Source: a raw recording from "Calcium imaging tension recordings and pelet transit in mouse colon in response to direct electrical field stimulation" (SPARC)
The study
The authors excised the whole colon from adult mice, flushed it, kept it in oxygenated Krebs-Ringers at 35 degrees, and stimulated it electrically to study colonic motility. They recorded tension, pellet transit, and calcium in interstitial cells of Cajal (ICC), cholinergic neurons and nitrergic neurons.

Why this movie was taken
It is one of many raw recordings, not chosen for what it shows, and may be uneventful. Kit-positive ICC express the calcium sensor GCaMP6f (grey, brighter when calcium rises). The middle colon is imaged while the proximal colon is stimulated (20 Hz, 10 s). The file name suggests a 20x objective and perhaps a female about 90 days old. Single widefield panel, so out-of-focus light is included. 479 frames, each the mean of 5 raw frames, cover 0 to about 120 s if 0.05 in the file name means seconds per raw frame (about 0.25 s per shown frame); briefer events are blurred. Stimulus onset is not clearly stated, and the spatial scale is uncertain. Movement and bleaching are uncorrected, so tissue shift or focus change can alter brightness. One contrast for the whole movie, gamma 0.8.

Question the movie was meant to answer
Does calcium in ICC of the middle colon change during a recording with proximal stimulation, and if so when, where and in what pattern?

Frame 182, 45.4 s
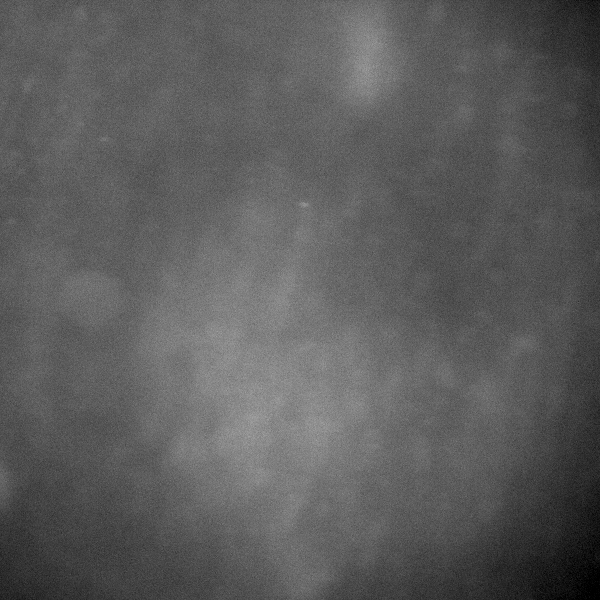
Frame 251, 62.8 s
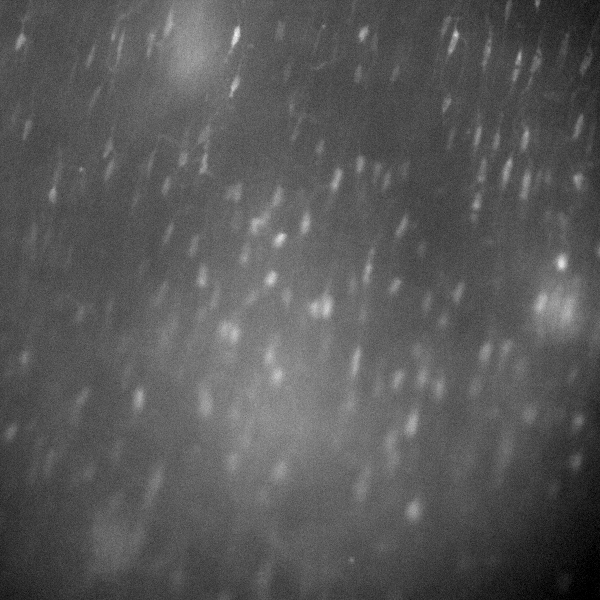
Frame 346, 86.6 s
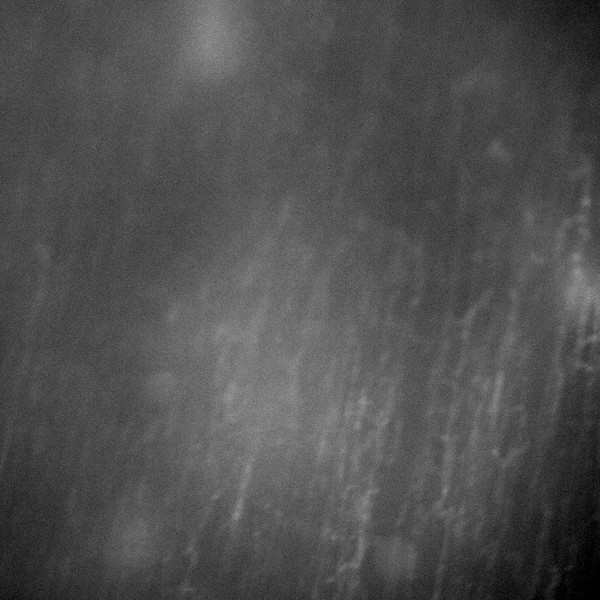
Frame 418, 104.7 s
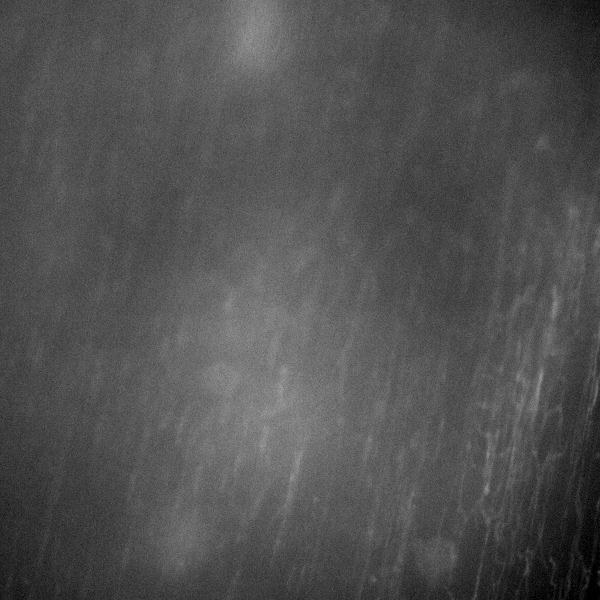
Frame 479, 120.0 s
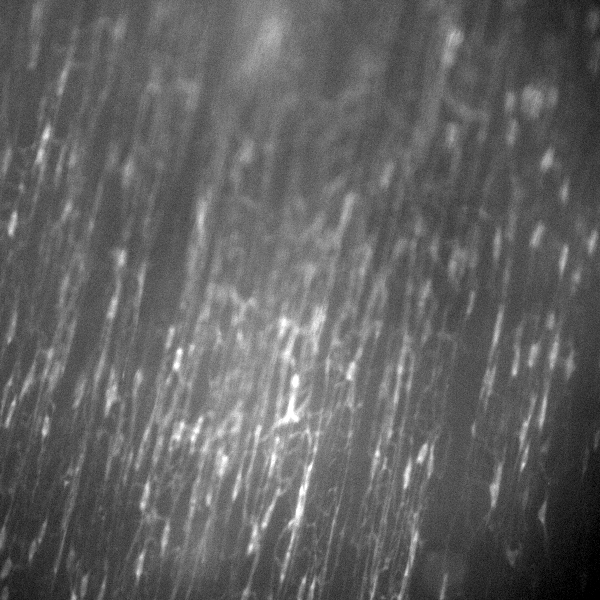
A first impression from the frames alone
The side that leads each calcium wave reverses gradually over many cycles, with no missed wave. Seen: the first waves enter from one edge and cross in about 1.5 s. After the large movement the delay falls to about 0.4 s at 61 s and about zero near 74 s. It then reverses, and the opposite edge leads by 0.5-0.6 s at the end (82.1, 95.9, 104.7 and 109.7 s). Recognisable cells are nearly back in place by 120 s, so a different patch of tissue in view does not explain the reversed order. Known: isolated ICC networks can change activation order at a steady frequency. Inference: a slow slide through synchrony fits coupled oscillators whose intrinsic frequency gradient has inverted and whose phase lag is still settling. It fits less well with one pacemaker site abruptly replacing another. If these are circular-layer cells, row-to-row spread runs along the gut, so the local oral/anal wave direction would have flipped, possibly as a lasting effect of the stimulus. Against a pure stimulus effect, the delay had already fallen from about 1.5 to 1.1 s by 22.8 s.

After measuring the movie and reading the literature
Gut pacemaker waves change leading edge, beats kept
In one recording of mouse colon, calcium waves in pacemaker cells first reached the left edge before the right, became nearly simultaneous about half a minute after the probable stimulus, and then reached the right edge first, with all 25 beats present on both sides.

First, what is missing or went against the claim. There is no unstimulated recording, no wide view and no record of which edge is oral, so cause, source and gut direction are untested. The lasting change of leading edge occurs in 1 of 3 scorable Kit movies. And it is not a full reversal: in the last three waves the left part again leads the centre in 25-30 of 30 rows.

What is seen is clear. Interstitial cells of Cajal in this piece of middle colon fire one wave about every 5 s. The left edge leads in 28-30 of 30 rows in all 15 waves up to 69.8 s, in about half the rows at 74 s, and in 0 of 30 rows in all 8 waves from 83 s on. The edge delay goes from about +1.7 s through zero to about -0.5 s. Re-identified cells confirm it: the right patch lags the left by 1.19 s in the first wave and leads by 0.66 s at 115.5 s. First and last fields nearly superimpose. Both sides show 25 waves. At 70-74 s most of the field fires within about 0.3 s. Splitting the movie into odd and even frames gives the same course, so frame averaging does not produce it, though signs within 0.1-0.2 s of zero are soft.

A slow relaxation fits better than a step, as expected for coupled oscillators, where wave direction follows small rate differences (framework). An inverted frequency gradient was not measured. The two-sided final pattern points to a right-hand leading region added to the left one; two fronts or a rotating source remain possible.

The stimulus probably begins near 42 s, from the ChAT signal and disturbances in the Kit movies. Rhythm quickening and delay collapse follow in 3 of 3 scorable Kit movies. In the other two the original order returns or is never lost; a brief opposite order in one is weak. Against a stimulus cause, one movie's same-cell delay moved from 0.44 to 1.82 s before stimulation, and the main movie was already changing at 22.8 s.

The nearest paper opened is PMC3618275: rat colon ripples often change direction and run retrograde after large contractions. PMC12163215 shows vagal reversal of gastric waves in 2 of 6 rats. What is left is the cell-resolved, wave-by-wave passage through synchrony in colonic ICC, in one movie, not found in a limited open-access search. I score it a new case of a known kind.

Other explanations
1. Two competing fronts: a second leading site beyond the right edge gradually gains on the left one, and the meeting zone shifts inward (about 25%). For: left leads centre again in 25-30 of 30 rows at 105.9-115.5 s while right leads left in 30 of 30. Against: no steep V sweeps across the field at 56-92 s; total spread falls to 0.32 s. It merges with the coupled-oscillator account if the two sites are coupled. 
2. Source rotating around the field at fixed conduction speed (about 15%). For: along-fibre gradient goes from about +0.4 to -0.5 s. Against: near-synchrony of the whole field would need very fast along-fibre conduction. A wider view is needed. 
3. Motion, focus, changed tissue or averaging (about 3%). Against: same-cell matches, first-versus-last shift (17,3) px, odd/even agreement. Exact mid-movie values are less certain. 
4. Abrupt replacement of one pacemaker (about 2%). Against: smooth course and worst fit. 
On cause: spontaneous wandering versus stimulus. For wandering: in other2 the same-cell delay grew from 0.44 to 1.82 s before any stimulus, and in main it fell at 22.8 s.

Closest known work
Nearest opened: PMC3618275 (passages). Rat colon ripples at 6-14/min often changed direction, and retrograde ripples follow long-distance contractions for 30-60 s. Same: a colonic rhythm of this frequency changes direction, also after strong motor activity. Differs: wall diameter in rat, not ICC calcium; no wave-by-wave passage through synchrony in the passages read. 
PMC12163215 (passages): vagal stimulation in rats changed gastric slow-wave direction from one cycle after onset, with complete reversal in 2 of 6 and recovery after about 34 s. Same: nerve stimulation can reverse order within a few cycles. Differs: stomach, ectopic activity, during stimulation, recovers. 
PMC7494877 (passages): intestinal phase waves, lag set by detuning and coupling. Framework only; small intestine with dislocations. 
PMC4740389 (passages): local natural-frequency gradients drive phase waves in different directions; V-shaped and zigzag waves under carbenoxolone. Same: mechanism, V shapes. Differs: small intestine, model and drug. 
PMC7806270 (passages): mouse colon submucosal ICC calcium waves, about 15 cpm. Same sensor and rhythm. Differs: no reversal or stimulation in passages read. 
Left as new: same-cell, wave-by-wave timing of the change in colonic ICC, in one movie.

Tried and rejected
- Whole-field shift: rejected as cause by same-cell timing. 
- Shorter period alone: changes about 15%, cannot change the sign. 
- Averaging of 5 raw frames: 0.25 s per frame is comparable to delays near zero, so signs at 70-79 s are soft; it cannot create shifts from +1.7 to -0.5 s, and odd/even halves agree. Fixed contrast with gamma 0.8 is monotonic and would not reorder edges. Single widefield plane, no projection. 
- Full reversal of the whole field: rejected (left half). 
- Transient reversal in other4: not established. 
- Phase slip: none in main. Other4 gives 28 left and 29 right peaks; motion and record edges make it unreliable. 
- Other3 fits erratic, discarded. First registration script failed, replaced. 
- Not runnable: unstimulated control, tetrodotoxin, wider view, oral/anal direction, speed in mm/s.

